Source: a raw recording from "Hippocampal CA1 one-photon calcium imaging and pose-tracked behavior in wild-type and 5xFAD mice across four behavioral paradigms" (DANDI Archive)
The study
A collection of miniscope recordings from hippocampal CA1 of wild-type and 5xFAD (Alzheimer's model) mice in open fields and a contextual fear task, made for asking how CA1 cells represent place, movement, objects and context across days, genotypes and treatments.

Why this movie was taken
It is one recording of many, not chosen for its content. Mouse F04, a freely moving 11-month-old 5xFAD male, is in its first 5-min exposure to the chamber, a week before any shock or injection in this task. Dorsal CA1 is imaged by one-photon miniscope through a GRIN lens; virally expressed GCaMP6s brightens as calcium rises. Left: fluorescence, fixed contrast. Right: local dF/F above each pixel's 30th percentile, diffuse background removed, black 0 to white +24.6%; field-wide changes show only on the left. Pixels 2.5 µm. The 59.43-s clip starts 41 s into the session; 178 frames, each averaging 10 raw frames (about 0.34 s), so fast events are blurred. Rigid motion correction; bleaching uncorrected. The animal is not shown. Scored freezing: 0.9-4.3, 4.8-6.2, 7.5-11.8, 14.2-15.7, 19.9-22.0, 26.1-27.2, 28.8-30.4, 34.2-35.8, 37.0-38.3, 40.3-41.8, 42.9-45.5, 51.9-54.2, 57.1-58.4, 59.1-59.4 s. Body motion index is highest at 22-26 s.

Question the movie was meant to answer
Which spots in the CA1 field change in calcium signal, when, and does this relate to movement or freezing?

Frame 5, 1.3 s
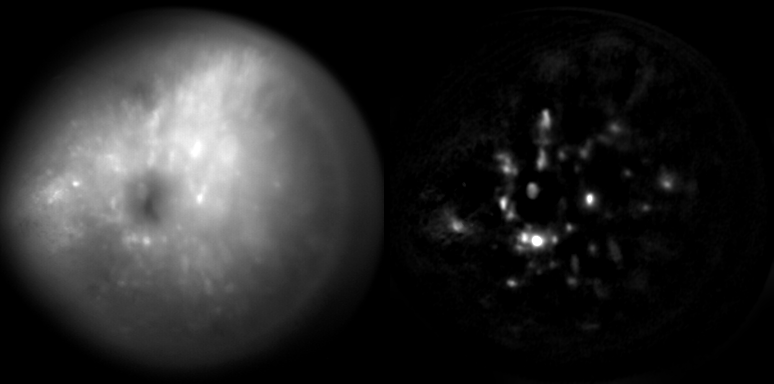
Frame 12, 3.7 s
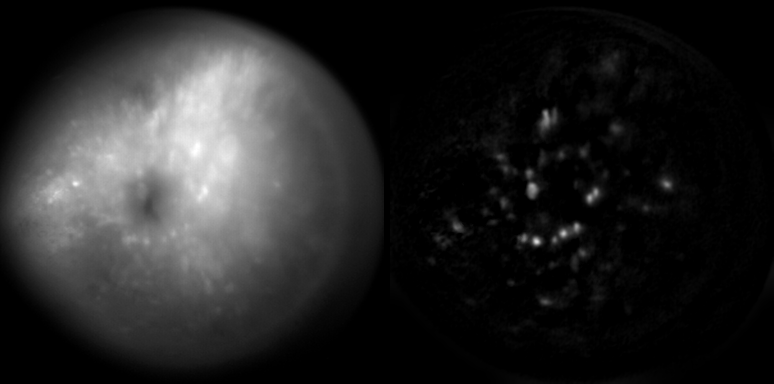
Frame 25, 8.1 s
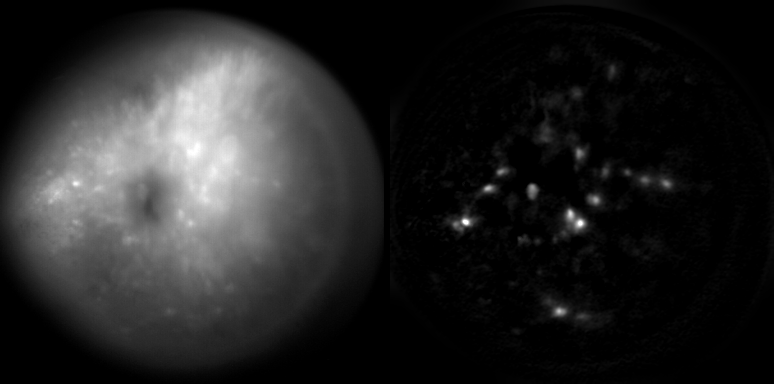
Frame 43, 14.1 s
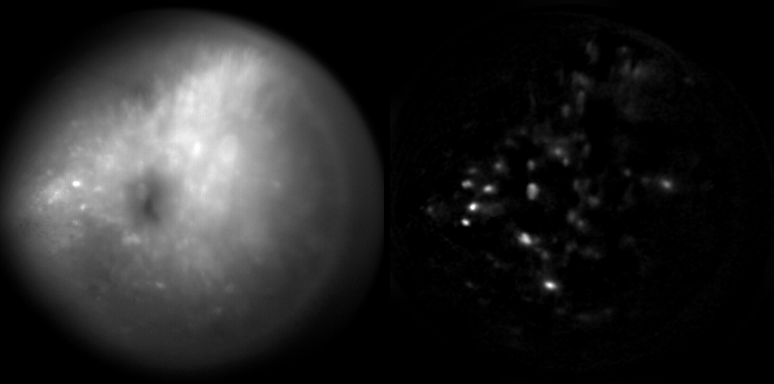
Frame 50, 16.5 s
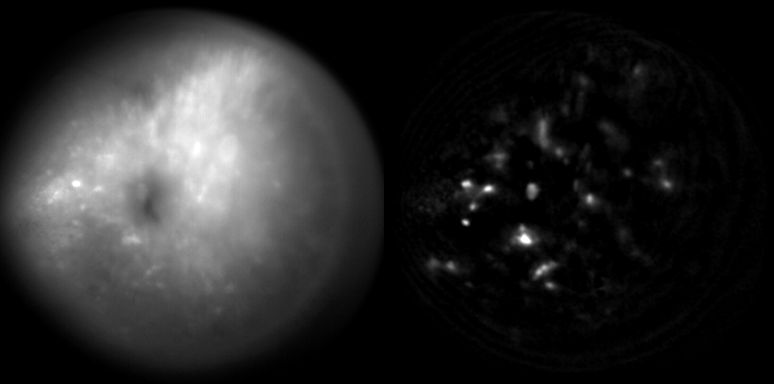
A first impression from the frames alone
A set of about six sites lit at the first scored pause returns about 50 s later at another pause onset. Seen in the close-ups: at 1.3 s the lit sites include a stacked pair left of the patch, two neighbours on the lower border, a far-below cell and a broad cluster-side source. At 52.4 s sources light at what look like the same sites, with relative strengths changed. Scored pauses began at 0.9 and 51.9 s. The notes linked only a few weak sites at 1.0-1.3 s to the later set; the match looks wider and takes in the lower-border cell that was brightest at 1.3 s, the far-below cell and the bushy source. At 34.2 s, another pause onset, at least the spot and the lower-border cell lit again. This qualifies the summary's statement that the map after vigorous movement resembled the earlier one very little. Inference: a place where the mouse stops, an orienting act, or reactivation during immobility (awake ripples are known at pauses) could recall the set. A stereotyped focus shift on stopping could mimic it, but decay over more than a second and sparing of other sources argue against that. The isolated cell across the patch did not return and the persistent cell was new, so the match is partial.

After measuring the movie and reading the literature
A few hippocampal cells light together twice, 51 s apart
In one mouse's hippocampus, about four to six cell-like spots that lit within a second of each other at 1 s did so again at 52 s, both times as the mouse stopped, but 10 of its 14 pauses recruited none of the five spots counted, and similar returns occur in other recordings, so this looks like ordinary repeated activity, perhaps tied to place, and not a shown 'pause' signal.

The deciding tests come first. Whether the mouse was at the same place, or facing the same way, cannot be tested here. Whether pauses in general recruit these cells could be tested and came out against: the five automatically detected sites all light at 2 of 14 pause onsets, and 10 of 14 recruit none. Once those sites are removed, no other preference for pause onsets remains (3 sources against 2.08 expected, p 0.34).

What is seen: of six sites named by the first reader, three return at 52 s within about 0.4 px of where they lit at 1 s. Two more return with doubt, one because it was weak at first, one because it is displaced by about 6 um. One does not: it was already fading from an earlier event. A seventh site, at the top of the patch, also returns. The signals rise in a frame or two and halve in 1-4 s, as calcium signals do, with image shifts of 0.1 px or less. Other bright early cells stayed silent, so the return is partial.

Is it beyond chance? In the default detection, six of 149 sources are shared and no shuffle matched that (0 of 500, 0 of 300). But the answer depends on how sources are detected. Over 36 settings it is the best-matched pair in 18 and significant after searching all pairs in 8; 0 of 8 in a check, where two plainly visible sites were lost. The moments were also picked by eye. I regard the return as probably real and its strength as unsettled.

Could processing have made it? The measurements use the fluorescence panel, so display saturation and the percentile baseline do not matter. Averaging ten frames blurs order, so 'together' means within about 0.7 s. The first event has only three baseline frames, and the clip is about a fifth of the session (1780 of 8935 frames).

Returns of other sets are robust in 2 of 5 other movies, the same mouse later and a wild-type outside freezing, and mixed in three. In the wild-type return, at least two of ten sources do not decay like calcium. So returning sets are not peculiar to pauses or to this mouse. A place or view return is my best guess, untested; ripple reactivation, an orienting act and chance remain.

The nearest paper opened, PMC6971911, already reports repetitive synchronous CA1 activity in a novel context; PMC13400744 reports place coding in immobility. What is left is one coincidence with two pause onsets in one clip. The record reports nothing on it.

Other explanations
1. Pause-onset (stopping or orienting) ensemble, about 18%.
For: the five detected sites all light at 2 of 14 onsets (0.9, 51.9 s), two at 34.2 s, one at 4.8 s; 7 sources have all events at onsets vs 2.2 expected, p 0.028.
Against: 10 of 14 onsets recruit none of the five. With the set removed the excess disappears: 3 vs 2.08, p 0.34, so the p 0.028 only restates the observation. Event rate at onsets 6.62 vs 5.36, p 0.11; pause-pair overlap p 0.12; largest overlap p 0.11. In S3, pause-pair overlap p 0.01 but onset rate p 0.12, in a clip that is mostly freezing.

2. Awake-ripple reactivation, about 15%.
For: near-synchronous onset at immobility.
Against or untested: no field potential; 0.34-s frames cannot show a ripple.

3. Chance overlap of active cells, about 18%.
For: over all pairs p<0.05 in only 8 of 36 settings, 0 of 8 top in a check.
Against: 0 of 500 and 0 of 300 in the default detection; a has only two large events, with footprint r 0.98.

4. Motion or focus artefact, about 3%: shifts <=0.1 px, slow decays, other sources spared. A local out-of-plane shift is not directly testable.

5. Disease-related hypersynchrony, about 1%: set returns are also in a wild-type clip; one clip per genotype comparison is not a test.

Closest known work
Nearest: PMC6971911 (passages opened). Same: miniscope CA1 calcium imaging in freely moving mice; repetitive synchronous population activity during novel-context exploration, in wild-type. Differs: another mouse line; no pause-onset link in the passages read. Left as new: only that one returning set in one clip coincides with 2 of 14 pause onsets.
PMC13400744 (passages opened): CA1 place cells encode location in immobility, driven by cells that raise firing at state transitions. Differs: head-fixed electrophysiology.
PMC12517686 (passages opened): synchronous CA1 ensembles in novel exploration during immobility and locomotion. Differs: voltage imaging, about 25 ms windows.
PMC9793868 (passages opened): same kind of task (CPFE), CA1 ensembles matched across days, not seconds.
PMC12405281 (passages opened): 5xFAD CA1 calcium imaging in fear conditioning; no such set in the passages read.
PMC8775446 (passages opened): place cells in first exploration, requiring repeated firing at visits.

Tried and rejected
Motion and repeated frames: rejected. Chance: rejected in default detection, not in many other settings, so left open. General pause-onset effect: not found once the set itself is removed (also 15). Same sites in S3: untestable, poor registration. Site c as a returning cell: rejected. The reader's statements that the cell across the patch did not return and that the persistent cell was new (from about 37 s) both hold.

